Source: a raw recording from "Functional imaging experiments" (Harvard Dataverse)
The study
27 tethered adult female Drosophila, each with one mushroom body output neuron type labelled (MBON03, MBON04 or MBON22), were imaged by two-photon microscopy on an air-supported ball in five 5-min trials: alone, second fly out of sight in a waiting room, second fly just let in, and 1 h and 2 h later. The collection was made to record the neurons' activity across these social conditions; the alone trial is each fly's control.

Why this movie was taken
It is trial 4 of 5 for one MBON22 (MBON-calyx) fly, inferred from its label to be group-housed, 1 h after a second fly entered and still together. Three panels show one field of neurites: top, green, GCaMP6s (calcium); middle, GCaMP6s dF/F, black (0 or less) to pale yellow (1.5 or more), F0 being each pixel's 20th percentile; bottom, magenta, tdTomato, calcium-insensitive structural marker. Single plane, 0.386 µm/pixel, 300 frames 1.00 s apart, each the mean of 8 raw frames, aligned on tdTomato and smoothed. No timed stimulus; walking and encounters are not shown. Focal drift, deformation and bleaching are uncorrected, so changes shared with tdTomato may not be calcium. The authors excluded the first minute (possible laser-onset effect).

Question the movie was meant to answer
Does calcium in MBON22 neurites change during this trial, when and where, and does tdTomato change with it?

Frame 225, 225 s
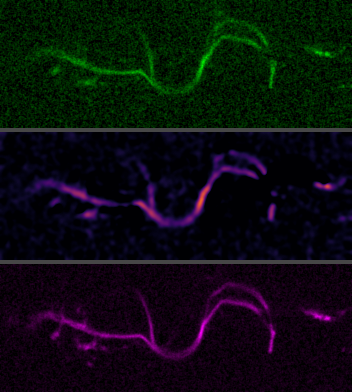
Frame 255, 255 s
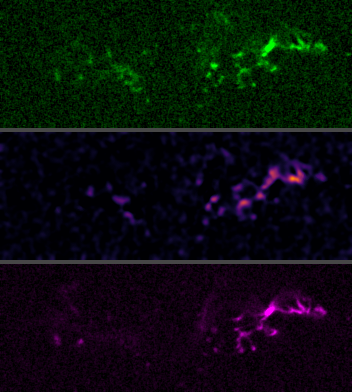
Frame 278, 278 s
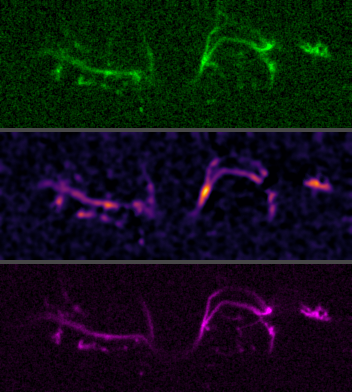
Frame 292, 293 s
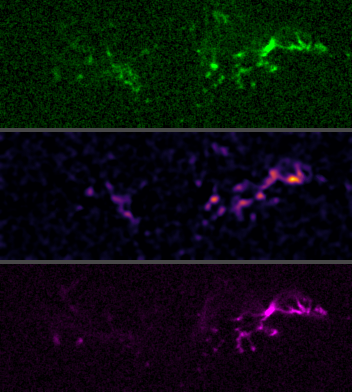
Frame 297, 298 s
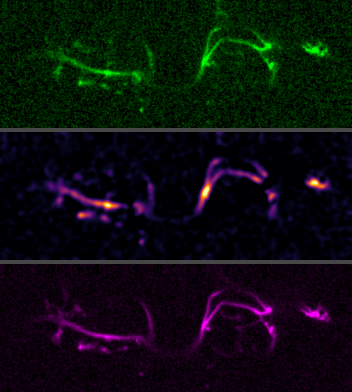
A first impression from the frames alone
Slow arbor-wide GCaMP6s fall and overshoot, about 50 s from trough to peak, that tdTomato does not follow. At matched depth, my notes put GCaMP6s about a quarter low at 211-217 s, 13% low to 246 s, level at 247-255 s, about a fifth high at 259-266 s and about 8% high by 267-280 s. tdTomato at those depths changes by only a few per cent. The best pair is 212 and 265 s: nearly the same plane, but nearly twice the GCaMP6s in the lateral cluster with about a tenth more tdTomato. 231 s also shows branch point, straight process and cluster in tdTomato with very weak dF/F, whereas 257 s shows related structures with strong dF/F, although 231 s is blurrier. Monotonic bleaching cannot produce an overshoot. A change in tonic drive or neuromodulation is inferred. Similar slow swings occur in this fly's alone and out-of-sight trials, so the event need not be social.

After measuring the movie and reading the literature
Slow, two-sided calcium dip and rebound in MBON22
In one recording of one fly, calcium-indicator brightness in the labelled neurons of both brain hemispheres dropped by about a fifth for roughly 35 seconds and then rose above its earlier level, while a calcium-insensitive marker at the same depth barely changed; a similar rise occurred when the fly was alone.

This is one event in one movie of one fly. Ball tracking, a second fly and a green control without calcium sensitivity were not available, so its cause is untested.

MBON22 collects input in the mushroom body calyx (established knowledge). In this trial the brain moves repeatedly along the optical axis, so much of what the dF/F panel shows is different neurites entering the plane. Comparing only frames with the same tdTomato shape, GCaMP6s is about a fifth low at frames 210-246, level at 247-255 and about 15% high at 256-266; tdTomato residuals stay within about 6%. In 16 of 16 low-to-high pairs green rises more than red (x1.27 v x1.01), and in 14 of 14 when no partner is reused. The dip below earlier frames holds in 25 of 26 pairs and the overshoot in 24 of 24. Six named branches rise x1.19-1.33. Among 136 comparisons earlier in the movie the largest net change was 0.11, against about 0.24 here. The 212 v 265 s pair is real but the extreme.

The course is a low plateau, a fast recovery near frame 246 and a second rise at 262-266, not one 50 s ramp.

Could processing make it? Each frame averages eight raw frames and the plane jumps, so depths mix. The 2 h trial jumps as often and shows almost no residual, and the three still-frame pairs agree. But 21 of 37 low frames had no match, and the onset is not measurable. Background is slightly lower in the bright epoch. Against a pure MBON22 calcium reading, green-rich, tdTomato-poor structures also rise, by x1.12; what they are is unknown.

I infer a change in ongoing calcium (about 0.7). Tonic drive or neuromodulation is inference. Movement is a possible partner: jitter is high in the trough and lower at the peak, but frames 150-185 are equally jerky without a dip. A social cause is unlikely, because a rise of similar size occurs in the alone trial (18/18 pairs). That is 1 repeat in 4 other trials; the out-of-sight fall coincides with falling background and is not counted, and two trials lack it.

The record reports no such result; the source paper was not found. The nearest paper opened, PMC10168698, describes broad, walk-linked calcium changes in tethered flies. What remains is an MBON22 example of a familiar kind, and a caution that one trial's mean can shift 10-20% without a social event.

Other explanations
1. Residual focus, tilt or mixing of depths inside each 8-frame average (about 0.12 as the main cause). For: strong jumps, many unmatched frames, tdTomato residuals also correlated across hemispheres (0.87). Against: tdTomato flat per branch, 3/3 still pairs agree, 2 h trial clean.

2. Laser, gain, immersion or stray light (about 0.07). For: background drifts 10-20% late in this trial, and green-only structures rise a little. Against: tdTomato unchanged, background slightly lower in the high epoch. It probably does explain part of the out-of-sight trial's fall (background x0.79 green, x0.75 red).

3. Bleaching (below 0.03). No overshoot possible; tdTomato drifts about 5%.

4. Non-calcium GCaMP effects such as pH or metabolic state (about 0.08). Not testable here.

Within calcium:
5. Movement-linked (about 0.35). For: jitter 0.17 at frames 211-246 and 0.066 at 256-266; in the alone trial 0.100 before and 0.055 during the rise, slow correlation -0.52. Against: jitter is equally high (0.171) at 150-185 without a dip, lowest (0.013) at 188-210 without a rise, and correlates only -0.23 here. Jitter is not ball speed.
6. Social encounter (about 0.1). No encounter timing; a like-sized rise occurs alone.

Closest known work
NEAREST OPENED: PMC10168698 (passages read). Whole-brain GCaMP imaging in tethered flies: activity rises broadly with walking, not with grooming; some serotonergic neurons are inhibited during walk. Same: spatially broad, state-linked calcium changes without an imposed stimulus. Differs: tied to walk bouts, and the passages read do not mention MBON22 or a depth-matched slow dip and overshoot. What is left as new is only the example in MBON22 neurites, from one fly.

PMC7318612 (passages read): z-motion correction in mouse boutons with a structural channel; same measurement logic, other animal and aim.

PMC7909955 (passages read): connectome listing MBON22; anatomy only in what was read.

PMC10945696 (searched inside): no match for MBON22 or MBON-calyx.

PMC7582864 (searched inside): social attraction and the mushroom body; the only match was a reference-list entry.

PMC10225628 (abstract only): larval calyx MBON-a1/a2 respond to high odour intensity; other stage, evoked.

PMC9536836 (abstract only): mating modulates dopaminergic neurons; other cells.

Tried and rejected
- Focus as the main cause: tdTomato matching per branch, unique partners, 2 h trial. Still-frame test leaves only 3 pairs, so it is weak support.
- Stray light or background: rejected for this event; not rejected for the out-of-sight trial, which is no longer counted as a repeat.
- Repeated frames: none; saturation about 0.1%.
- Within-plane onset at 189-210: not established; red also falls in the cluster (-0.17) and left spots (-0.35).
- 50 s ramp: replaced by plateau, fast recovery and second rise.
- 231 v 257 s: not used; blurred and different structures.
- Green-only structures as a clean control: they rise x1.12, so only a partial control.
- Simple movement explanation: frames 150-185 and 188-210 do not fit.
- Another fly: guessed file not available.

